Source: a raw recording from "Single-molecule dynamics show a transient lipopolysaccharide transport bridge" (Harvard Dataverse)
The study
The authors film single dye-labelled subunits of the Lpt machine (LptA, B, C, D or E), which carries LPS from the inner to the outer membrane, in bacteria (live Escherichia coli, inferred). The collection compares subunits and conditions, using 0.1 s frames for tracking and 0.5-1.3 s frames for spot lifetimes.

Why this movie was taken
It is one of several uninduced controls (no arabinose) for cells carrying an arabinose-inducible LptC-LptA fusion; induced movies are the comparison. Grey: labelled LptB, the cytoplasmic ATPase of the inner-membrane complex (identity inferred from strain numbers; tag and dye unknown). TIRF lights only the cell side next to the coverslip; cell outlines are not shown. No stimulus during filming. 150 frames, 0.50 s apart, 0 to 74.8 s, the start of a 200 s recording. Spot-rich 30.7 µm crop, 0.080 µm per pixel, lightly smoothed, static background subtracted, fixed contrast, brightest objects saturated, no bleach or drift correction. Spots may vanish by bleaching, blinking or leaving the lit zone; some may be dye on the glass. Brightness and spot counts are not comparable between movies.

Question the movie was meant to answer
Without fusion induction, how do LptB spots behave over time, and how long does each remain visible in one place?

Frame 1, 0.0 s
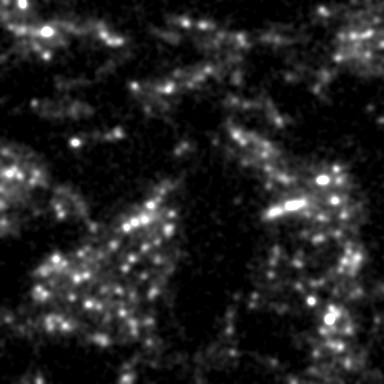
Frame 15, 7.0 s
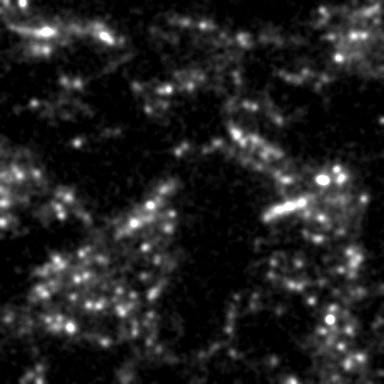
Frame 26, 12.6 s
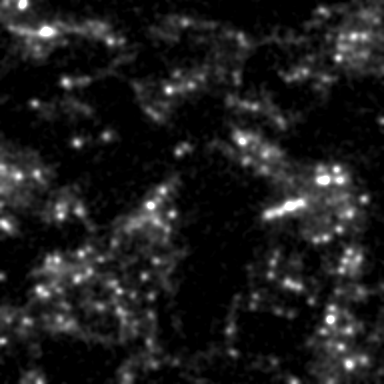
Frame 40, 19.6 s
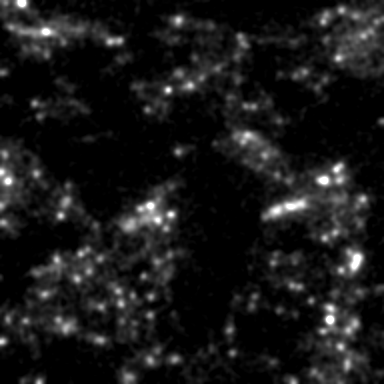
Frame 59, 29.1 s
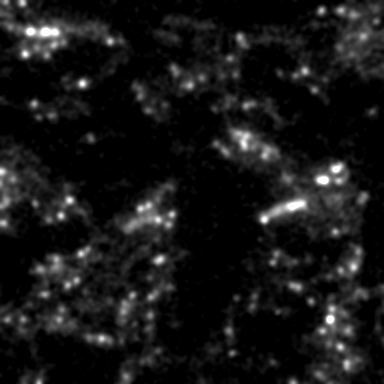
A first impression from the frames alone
One place in the patch is occupied by LptB at least four separate times. Seen: a spot lies within about 0.2 µm of the same place in the row at 0 s, again at about 31-32 s, again near 51 s during the mobile episode, and from 61.7 s to the end, with haze or nothing compact between. Known: LptD/E in the outer membrane barely moves, so an outer-membrane partner could mark a fixed docking site. Inference: a bridge remnant (LptD/E with LptA) may outlive each LptB visit and recapture inner-membrane complexes, so bridges would be reused rather than rebuilt. A dye with long dark periods, or chance revisits in a small patch, would look alike.

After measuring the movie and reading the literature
Passing protein spots, not a reused docking site
Labelled LptB spots come near one small place in four episodes, but only 1 of the 4 is a lasting stay, and the passes are no more frequent than chance crossings of a crowded patch would give, so reuse of a docking site is not shown.

First what is missing: the claim of a reused outer-membrane docking site needs an LptD channel and dark-time controls in fixed cells. Neither is in the data opened. The test that could be run, revisit frequency against chance, does not support the claim.

Seen: in one patch of one movie, compact spots come within about 0.2 µm of one place in four episodes: frame 1, frames 63-66, frame 103, frames 123-150. Only 1 of 4 is a dwell of at least 3 s: from frame 124 a spot sits still to the end, with 24-34 nm scatter. Frame 1 and frame 103 are single frames 179 and 176 nm away; frame 103 lies inside an excursion beginning and ending nearly 0.7 µm off. Injected spots mimicking static, crowded or blurred conditions mislocalise by at most about 70 nm in 90% or more of trials, so these two do not coincide with the late site. Frames 60-67 show a wandering spot that pauses about 2 s within 40-121 nm of it. That episode does coincide, and counts against my reading.

Chance: 8-20% of patch pixels have as many visits. Randomly placed mobile bouts hit the site about as often as real ones: 8 of 54 against 5.1 (p=0.13), 3 of 38 against 3.2, 3 of 27 against 2.2. Small numbers could hide a weak preference. Movie-wide, 2 of 55 late dwells had three or more earlier episodes, against 1.9 at brightness-matched points nearby; in five other movies, 0 of 57 against about 0.8.

Measurements leaning the other way: mean prior episodes per late dwell were about 0.50 against 0.34 in controls over 112 dwells (untested for significance), and same-place returns after true dark gaps numbered 14 in six movies against about 1.8 expected, in induced and uninduced cells, none at this site. Blinking or dye on the glass would give the same.

Processing: smoothing and static background subtraction could turn haze into weak peaks (frames 6, 22, 31), and saturation distorts frame 1. The crop was chosen for many spots, which raises chance crossings. TIRF projects a curved surface, so a shared pixel is not a shared membrane site. The clip starts at frame 1 and stops at 74.8 s of 200 s, so the first visit's start and the last dwell's end are unseen.

Literature: the source could not be opened and the record is silent. The nearest opened paper, PMC11912417, reports immobile outer-membrane proteins and clustered LptD, which makes the idea reasonable. Untested: cause, binding partner, single-molecule identity. Nothing new is established here.

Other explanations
(a) Fixed outer-membrane docking site recapturing LptB: about 5%. For: frames 63-66 and the general excesses above. Against: 1 dwell in 4 episodes, chance-level frequency here, 2 of 55 vs 1.9 expected movie-wide. The decisive tests, LptD in a second colour and fixed cells, are not in the data opened.
(b) One long-blinking dye fixed at the site: about 2%. Against: spots at frames 60-67 and 101-105 move in and out, and two episodes are about 0.18 µm off. It remains a good rival for the dark-gap returns elsewhere.
(c) Local-maximum artefact of the bright haze: about 5%, mainly for weak peaks (frames 6, 22, 31). Against for frames 63-66, 103, 124-150: strengths 76-132 versus about 20-50 for haze.
(d) Drift or focus change: drift of about 32 nm is too small for the offsets; focus was not measured separately.

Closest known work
Nearest opened: PMC11912417 (passages): LPS and outer-membrane proteins are immobile and LptD is clustered. Same: supports the premise of a fixed outer-membrane partner. Differs: no LptB tracking, no recapture.
PMC12498426 (opened, passages): cites Tork et al. 2023 (the source) for LPS binding extending bridge lifetime in vivo. Differs: NMR; the passages read do not describe revisits.
PMC10842706 (source): tried, not open.
PMC13742822 (opened, 1,786 characters, no match): bridge-junction structure.
PMC9972910, PMC8727689 (search abstracts only): bridge composition and stability.
Eight searches found no paper on repeated LptB capture at one site. Left as new: nothing established by this patch.

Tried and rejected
A first count of same-site returns gave a huge excess (51 vs 1.7 at gaps over 15 s, main movie). Rejected: without requiring the site to go dark, one dwell dimming below threshold is split into several. Requiring darkness left 6 (about 0.9 expected). Free Gaussian fits often hit the width limit in the haze; band-pass peaks, checked by injection, were used. Injections use a modelled blur and, for frame 1, modelled neighbours on later frames.
Not possible here: fixed cells, a second colour for LptD, uncropped raw data.

